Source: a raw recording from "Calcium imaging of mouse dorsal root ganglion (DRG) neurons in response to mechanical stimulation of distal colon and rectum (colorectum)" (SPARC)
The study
The authors image dorsal root ganglia (DRGs) ex vivo, still connected to the mouse colorectum, to find which sensory neurons respond to mechanical and chemical stimulation of the gut and in which ganglia they lie.

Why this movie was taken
It is one of many recordings made to survey ganglia at different spinal levels; it was not picked for what it shows. T13 ganglion, mouse 20200924, saline group. VGLUT2 sensory neurons express GCaMP6f (brighter when calcium rises); widefield. Per the file name, the colorectum is distended in graded steps (15 to 60 mmHg); onset times are not recorded. "Lyr2" is not explained. Left: fluorescence as deposited, reduced in size. Right: the same field, aligned, showing each spot's rise over baseline relative to its surroundings (black none, white 6%), lightly smoothed. It hides field-wide changes; focus shifts, movement or debris can light it up, and rings or crescents during shifts are probably dust. 175 frames, one in 7 of 1225, so brief events can be missed. No time stamps (complete recordings last about 30 to 35 s); scale not recorded. Few neurons in a ganglion serve the colon.

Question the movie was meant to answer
Do any neurons in this ganglion change their calcium signal during colorectal distension, and if so which, when and for how long?

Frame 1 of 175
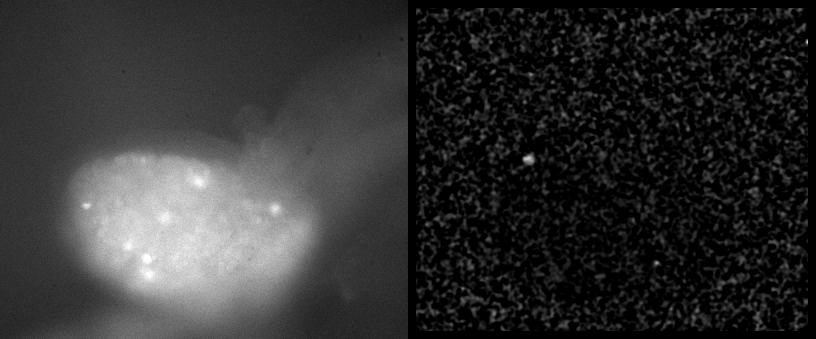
The T13 dorsal root ganglion holds the cell bodies of sensory neurons, each with one axon branch running to the periphery and another to the spinal cord. In this preparation the ganglion is still connected to the colorectum, so stretch-sensitive endings in the gut wall can fire when distension begins. Their spikes travel up the axon and, where they invade the soma, open voltage-gated calcium channels; GCaMP6f reports the calcium rise. In lumbosacral ganglia only about 3% of VGLUT2 neurons were traced from the colon (PMC6513768), so most of these cells should stay silent as the pressure steps up.

The ganglion glows as a dense oval mass of overlapping somata, with a paler nerve or root trunk leaving one end. A handful of somata stand out from the haze, but steady brightness may reflect more GCaMP, higher resting calcium, poor cell health or a shallow position, so it does not mark them as responders. In the rise-over-baseline view these cells are quiet. One soma-sized spot at the ganglion's margin is already a few percent above its baseline while neighbouring stretches of margin are not, so a neuron is probably active there. Other distension recordings in this series show the first tug on the ganglion at about frame 9, so this activity probably precedes the first pressure step and is not driven by it.

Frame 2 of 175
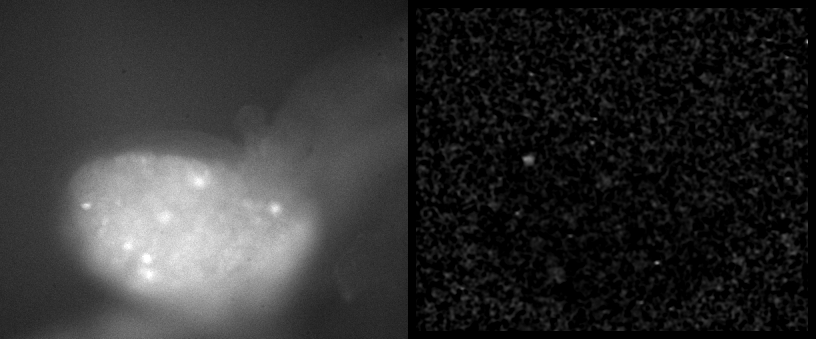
The marginal neuron's signal stays above baseline but is weaker, while the rest of the ganglion remains quiet. The spot keeps its compact, soma-like shape and its place at the ganglion's edge, which makes single-frame noise unlikely. If it is a neuron, its calcium may be falling after spikes fired before the recording began, as pumps and buffers clear calcium and GCaMP6f releases it. The interval is only about 0.2 s, judging from typical recording lengths, and the background speckle weakens too, so this small drop does not yet establish a decay. Edge movement also remains possible.

The steadily bright somata show no clear rise; a very faint patch near the lower pair is too close to the noise to count as a response. No new neuron has joined in, so there is no sign yet of recruitment by gut stretch, although distension may not have started.

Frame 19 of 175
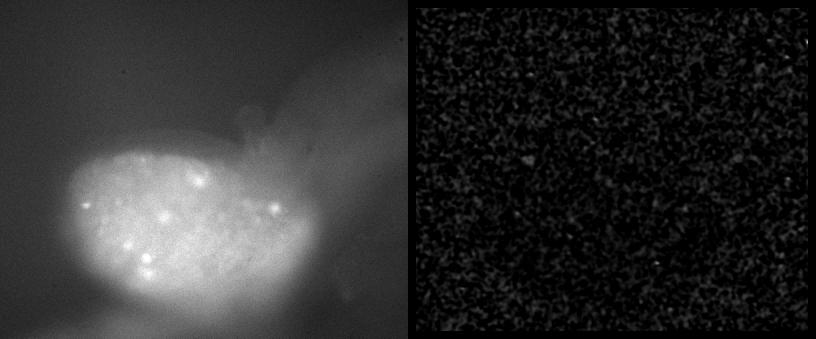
The marginal neuron loses part of its calcium signal over roughly 3 s (estimated from typical recording length), and no other cell becomes active. Its signal falls unevenly, still clear about a third of the way through, weaker by two thirds, and faintly present at the end, so the cell has probably slowed its firing rather than stopped. In a similar mouse preparation GCaMP6f followed single spikes in DRG somata at up to 4 Hz (PMC6513768), so a fade lasting seconds suits a thinning spike train better than slow recovery from one burst. The neighbouring margin does not fade with it, which argues against a drifting edge.

The ganglion is tugged slightly at about frames 8 to 9. Other distension recordings in this series, from other ganglia and mice, show a tug at the same frame, so this is probably when the first and lowest pressure step reaches the gut. The marginal neuron shows no lasting increase with it, the steadily bright somata show no sustained rise, and no new soma joins. Endings that answer gentle stretch probably belong to neurons in other ganglia or outside this focal plane.

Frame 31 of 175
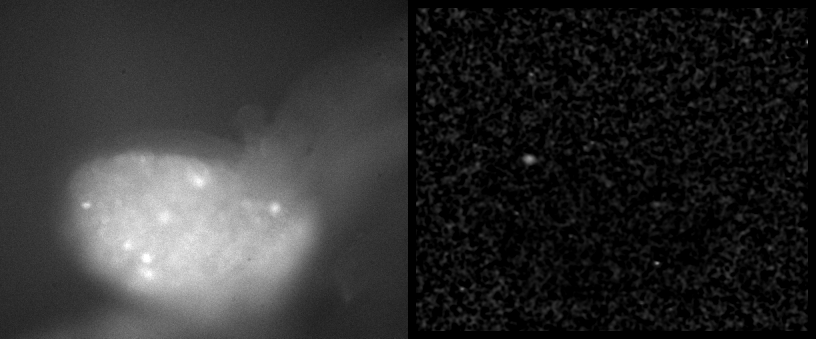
The neuron at the ganglion's margin is now raising its calcium again: its signal sinks into the speckle early in the interval, returns, then climbs steadily to a compact, soma-sized spot a few percent above its surroundings. The climb takes roughly 1.5 s, estimated from typical recording length. A single spike would give a quick jump and then a decay, so this ramp more likely reflects a train of spikes whose calcium entry outpaces clearance. Return to the same place after a dip makes a neuron more likely; this cell may fire in bouts.

The neighbouring margin does not brighten and the somata show no displacement that matches the climb, so edge movement is unlikely. No other soma rises with it. The first pressure step has probably been held since about frame 9, so this bout starts about 3 s into it rather than at its onset, and the cell was already active before it. That timing favours spontaneous firing over gut drive, although a slowly developing response cannot be excluded.

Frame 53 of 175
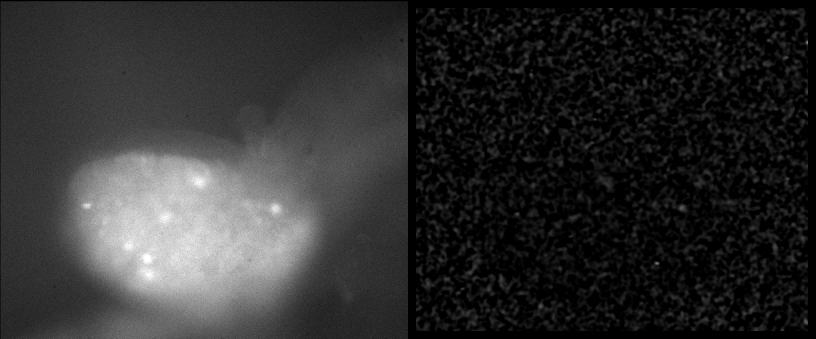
The marginal neuron ends its second bout here. Its calcium signal holds as a compact spot for about 2 s (estimated from typical recording length), as expected if continued spiking balances clearance. It then falls steeply within about 0.7 s to a weak remainder that flickers near the speckle. Firing has probably slowed abruptly. GCaMP6f can follow such a fall, since it resolved single spikes at up to 4 Hz in DRG somata of a similar preparation (PMC6513768). The ganglion does shift slightly, but its neighbouring margin holds steady or brightens while this spot dims, so the edge movement runs the wrong way to explain the fall.

Judging from the shared tissue-movement schedule in other distension recordings, the first pressure step ends near frame 33 and the second begins near frame 41. The bout spans that release and the pause, and fades soon after the second step begins, so it does not follow the pressure. Two steadily bright somata, one near the margin and one near the trunk, show very faint rises by the end; the tissue has moved, so this is probably not recruitment. No neuron yet responds to gut stretch.

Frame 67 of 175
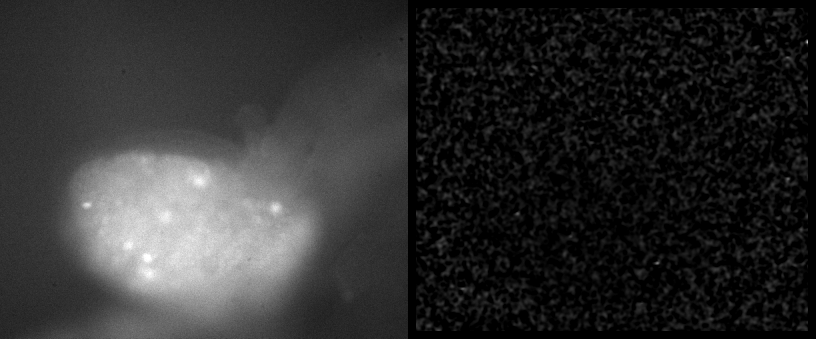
The ganglion stays essentially quiet over these roughly 2.5 to 3 s (estimated from typical recording length), with no soma showing a sustained calcium rise. The faint rises in the two steadily bright somata fade while those cells keep their steady glow, which supports movement or focus rather than recruitment.

At the margin a weak soma-sized spot reappears briefly early on, is lost, returns faintly later and is gone by the end. It lies where the marginal neuron fired before, so occasional spikes could produce these small calcium bumps. Each is barely above the speckle, and the ganglion shifts back and forth in this interval, so I do not count them as a third bout.

The second pressure step is probably held until about frame 65, when the ganglion moves back, as in other distension recordings of this series. Its hold therefore passes without driving any visible soma. High-threshold colonic afferents, common in the splanchnic supply to thoracolumbar ganglia, answer only noxious distension (PMC6288476), so silence at low pressure is not surprising. Sparse firing with little calcium entry could still be missed.

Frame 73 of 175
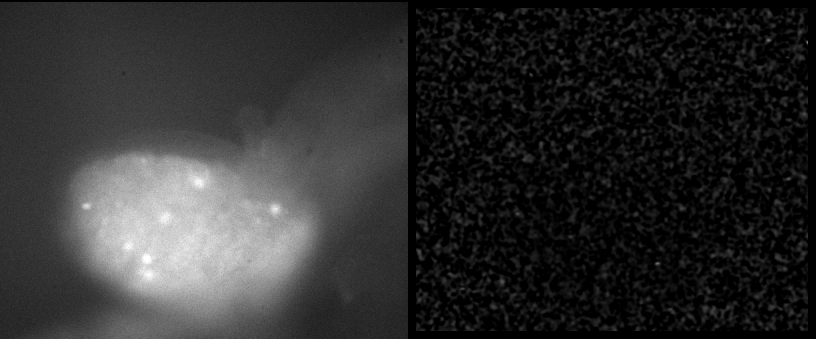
The ganglion stays quiet over this interval of roughly 1 s (estimated from typical recording length), with no soma raising its calcium above the speckle. The marginal neuron shows no new bout, and the steadily bright somata keep their glow without any matching rise. Their brightness therefore still looks like a resting property rather than ongoing firing.

One tiny point inside the ganglion, toward its trunk side, strengthens slightly and then fades, but it is much smaller than a soma and lies beside a dark speck in the raw image, so it is probably debris, not a neuron.

The somata shift together slightly at the very end. Other distension recordings of this series show a tug at the same frame, so the third pressure step probably begins here, and most of this interval is the pause between steps. Quiet is what an unstretched gut should give. The shift itself is not evidence of firing.

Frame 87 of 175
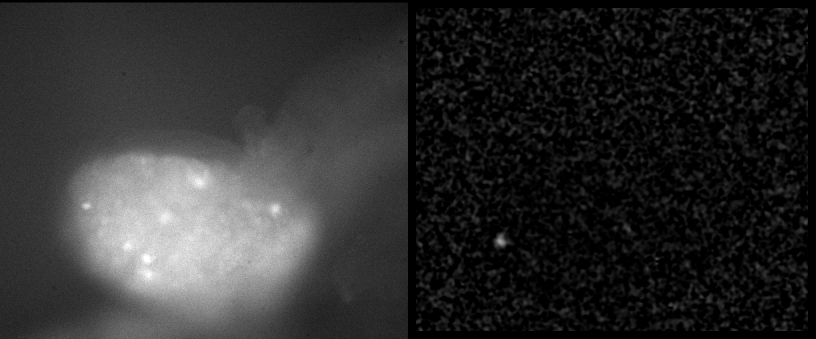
A single neuron at the end of the ganglion away from the trunk is probably responding to gut stretch, with the clearest soma-like calcium rise so far. The rise begins about 0.6 s after the tug that probably marks the third pressure step, strengthens over roughly 2 s (both estimated from typical recording length), and reaches about 4% above its surroundings. A spike train, with calcium entering faster than pumps clear it, would produce this ramp. The cell lies inside the edge and several soma widths from the marginal neuron, so it is a different cell. The ganglion was displaced abruptly, whereas this soma brightens gradually after it and the bright somata do not follow, so movement is a poor explanation. It stayed at baseline through the two earlier, weaker steps, as a high-threshold afferent would, although one coincidence cannot exclude spontaneous firing.

A weaker spot flickers at the marginal neuron's place and vanishes as the far-end cell peaks; brief firing there is plausible. A neuron deeper toward the trunk also begins to rise late in the interval, so far only about 1%.

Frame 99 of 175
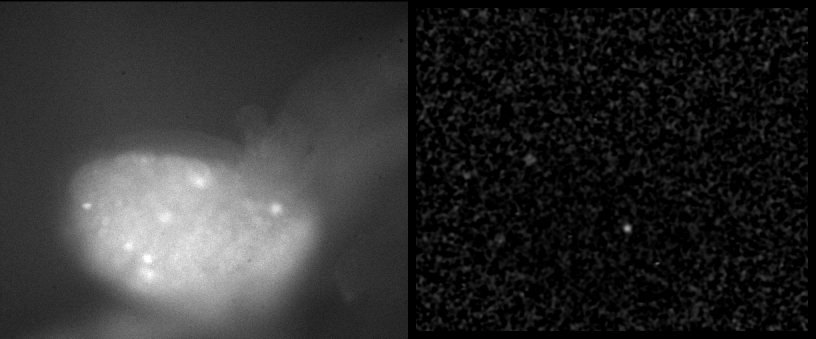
A neuron deep inside the ganglion toward the trunk is raising its calcium while the far-end neuron starts to recover. Its signal is barely above the speckle at the start, becomes a compact spot within about 0.7 s, and keeps building to about 3% at the end of this interval of just over 2 s (estimated from typical recording length). Such a slow build suits a modest spike train whose calcium entry outpaces clearance. The cell is not one of the steadily bright somata, so resting glow does not predict activity here.

The far-end neuron stays high, with some flicker, for about 1 s, then falls to roughly a third of its peak. The third pressure step is probably still held until about frame 98, so this neuron would be adapting to sustained stretch, as mesenteric afferents in the splanchnic pathway often do (PMC6288476). The opposite courses argue against one uniform focus change, and the interior position makes an edge artefact unlikely. A faint late spot at the margin lies where the marginal neuron fired before, so it may be active again. Distension could be driving both the far-end and deep neurons, but the deep cell's gradual build ties it less closely to the step.

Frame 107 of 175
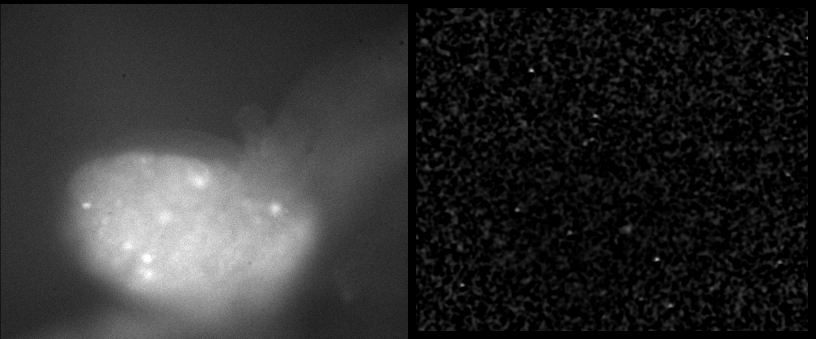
The deep neuron toward the trunk stays clearly active through the pause between pressure steps, so its calcium does not simply follow gut pressure. For over 1 s after the likely release near frame 98 (estimated from typical recording length), it remains about 3% above its surroundings with a modest dip, as continued spiking could produce. An afterdischarge or spontaneous firing would fit. The far-end neuron rises again briefly, then weakens.

The marginal neuron brightens, fades and returns in its familiar place, while neighbouring margin stays unchanged, so another short bout is the simplest reading. It peaks together with the far-end cell during the pause, which again does not follow pressure.

The ganglion is then pulled strongly at about frame 105 to 106. Other distension recordings in this series move at the same frame, so the fourth and highest pressure step probably begins here. The deep neuron drops to about half but remains visible, the far-end neuron keeps a faint rise, and the marginal neuron's signal is lost. Displacement or defocus may contribute to these drops. The tiny points that appear are dust displaced by alignment, not new neurons, and no soma jumps with the new step.

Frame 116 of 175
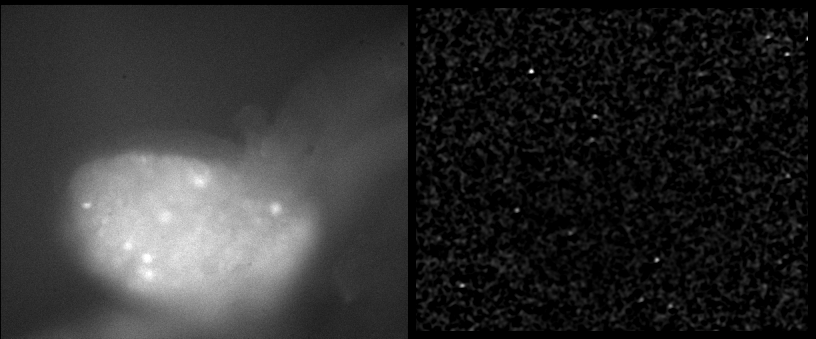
The deep neuron toward the trunk is probably ending its bout. A soft, soma-sized spot persists at about half its peak for roughly 1 s, weakens, and is nearly lost in the speckle by the end (estimated from typical recording length). If spiking slowed or stopped, calcium pumps would bring GCaMP6f back toward baseline in this way. The spot's survival through the strong pull on the ganglion favours a real cell, though continuing small shifts could have hastened its disappearance.

The far-end neuron keeps a faint rise of about 1% for the first half and then returns close to baseline. The marginal neuron stays mostly silent, and the steadily bright somata show no rise. The sharp points keep fixed positions, many outside the ganglion and some beside dark specks, which supports dust.

The ganglion remains displaced, so the fourth and highest pressure step is probably being held. Yet the deep neuron's calcium falls during it and no new neuron is recruited. That weakens a simple stretch response in the deep cell, unless the pull has carried responding somata out of focus.

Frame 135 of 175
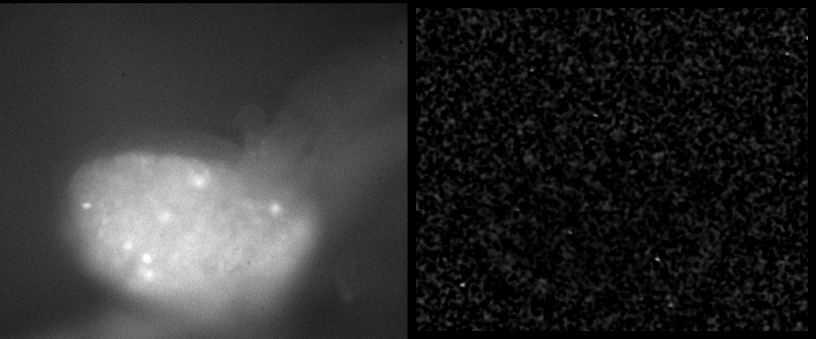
The far-end neuron is probably active again, more weakly, while the highest pressure step is held. Its calcium rises soon after the start of the interval, wavers between about 1 and 2% above baseline for roughly 2.5 s (estimated from typical recording length), and returns toward baseline as the ganglion moves back. Firing that lasts while the gut stays stretched and stops on release would give this course. The rise is small and the ganglion is displaced throughout, so a focus change could contribute.

The deep neuron toward the trunk does not rise again beyond a brief flicker, so its earlier bout had ended. The marginal neuron stays weak, and the steadily bright somata keep their glow without any matching change.

The sharp points hold until about frame 130, then nearly all dim together within about 0.5 to 1 s as the ganglion moves back. Separate neurons, some apparently lying outside the ganglion, would hardly clear calcium in unison, so these are dust. Other distension recordings of this series move back at the same frame, so this is probably the release of the last step. No soma fires at release.

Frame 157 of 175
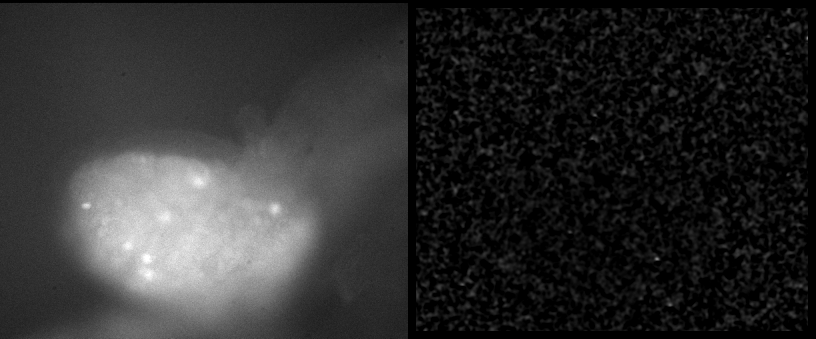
The ganglion's sensory neurons are mostly at rest over roughly another 4 s (estimated from typical recording length). The deep neuron stays at baseline. The far-end neuron shows only one faint rise, under 1% and lasting about 1 s late in the interval, too small to count as a bout. The marginal neuron gives small bumps and then, about three quarters of the way through, drops to its lowest level so far, while neighbouring margin barely changes. Its low-level firing may have stopped, although a slight dimming of the whole field at that moment means focus could contribute. The steadily bright somata keep their glow unchanged. The one persistent point inside the ganglion is far smaller than a soma and sits beside a dark speck, so it still reads as dust.

The fourth pressure step has probably ended near frame 130, and the tissue is now nearly still. Silence here is therefore what a relaxed gut should give, not a failure to respond. No neuron shows a lasting afterdischarge, though sparse spikes with little calcium entry could be missed.

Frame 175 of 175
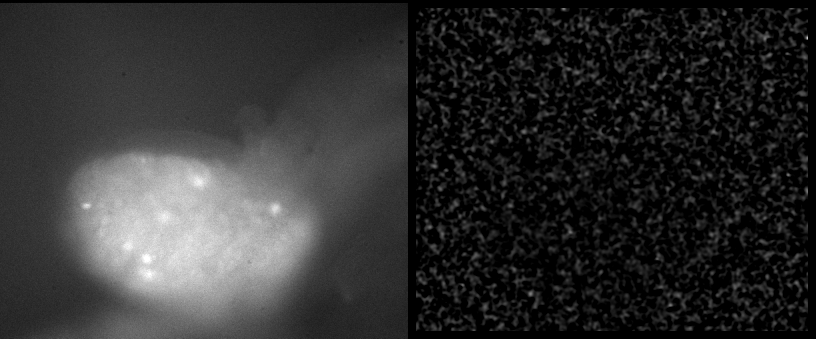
The ganglion's sensory neurons end the recording at baseline, with no calcium rise lasting through these final 3 to 3.5 s (estimated from typical recording length). None of the earlier candidates fires again, and the steadily bright somata keep their glow. A faint patch near one of them is too brief to count. The stronger speckle at the very end also covers areas outside the tissue, so it is noise rather than recruitment.

Over the whole movie, the best candidate for gut drive is the far-end neuron: it stayed silent through the first two inferred pressure steps, rose about 0.6 s after the third began and rose weakly again during the fourth. The deep neuron is also a convincing cell, but its bout outlasted the third step and faded during the fourth. The marginal neuron was active before the first step and followed none of them, so it was probably firing spontaneously. All gave rises of only a few percent. Step times are inferred from tissue movement, and sparse spiking could be missed. A repeat distension with logged pressure, evoking the same cells, would separate gut-driven from spontaneous firing.

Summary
Each sensory neuron in this T13 ganglion can carry signals from a peripheral tissue to the spinal cord. When spikes invade its soma, calcium enters and GCaMP6f brightens. Most VGLUT2 somata stayed at baseline throughout. The ganglion was tugged in steps, weakly at first and most strongly at the last. The same schedule recurs in a second recording of this ganglion and in L5 and L1 ganglia of other mice, but not in a shear-flow recording. It probably marks the four pressure steps, near frames 9 to 33, 41 to 65, 73 to 98 and 105 to 130. Published steps last 5 s (PMC6513768), so each frame is about 0.2 s. A marginal neuron was active before the first step, dipped, rose again at about 5 s and fell abruptly at about 9 s; it kept flickering later without following pressure. A far-end neuron rose about 0.6 s after the third step began, reached about 4%, declined while the step was probably still held, and rose weakly again during the fourth. A deep neuron toward the trunk built up during the third step, stayed high through the pause and faded during the fourth, above half its peak for about 5 s. After the last release, no sustained rise followed. Slow rises and falls suit spike trains, but spikes were not recorded.

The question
Probably yes, for one or two neurons. The far-end neuron is the best candidate: silent in the first two steps, raised from about frame 76 to 98 with its peak near 86, and again at about 1 to 2% in frames 117 to 130. The deep neuron is raised from about frame 79, peaks near 99, and is lost by about 117; it overlaps the third step but outlasts it, so its link is weaker. The marginal neuron, raised in frames 1 to 20 and 25 to 43 and weakly later, is probably spontaneous. The steadily bright somata did not respond. Frames 135 to 175 show no sustained response. Pressure was not logged, so step times are inferred from movement; weak, brief or field-wide responses could be missed.

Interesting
First, the far-end neuron may be a high-threshold afferent. Serosal and mesenteric afferents of the splanchnic pathway answer noxious distension, and mesenteric ones often adapt rapidly (PMC6288476). In the other recording of this ganglion, probably at another focal depth, a different soma also rose about 0.2 to 0.6 s into the third step. Confidence is moderate at best, because neither cell responded strongly to the fourth step, whereas an L6 neuron in this series rose with each of the last two steps and fell at each release. The strong final pull may have moved the T13 cells out of focus, or they may have desensitized. Repeated steps in random order with logged pressure would test this.

Second, the gut visibly pulls on the ganglion, so traction on the ganglion or nerve, rather than endings in the gut wall, might excite somata. Confidence is low. Gently displacing the ganglion without distension, and adding a calcium-insensitive reference dye, would separate these.

Third, the marginal neuron's bouts began before any step and did not spread to neighbouring margin, which suggests spontaneous firing. Confidence is moderate. Recording without distension, then with tetrodotoxin, would test for spiking, although some DRG neurons have resistant sodium channels.

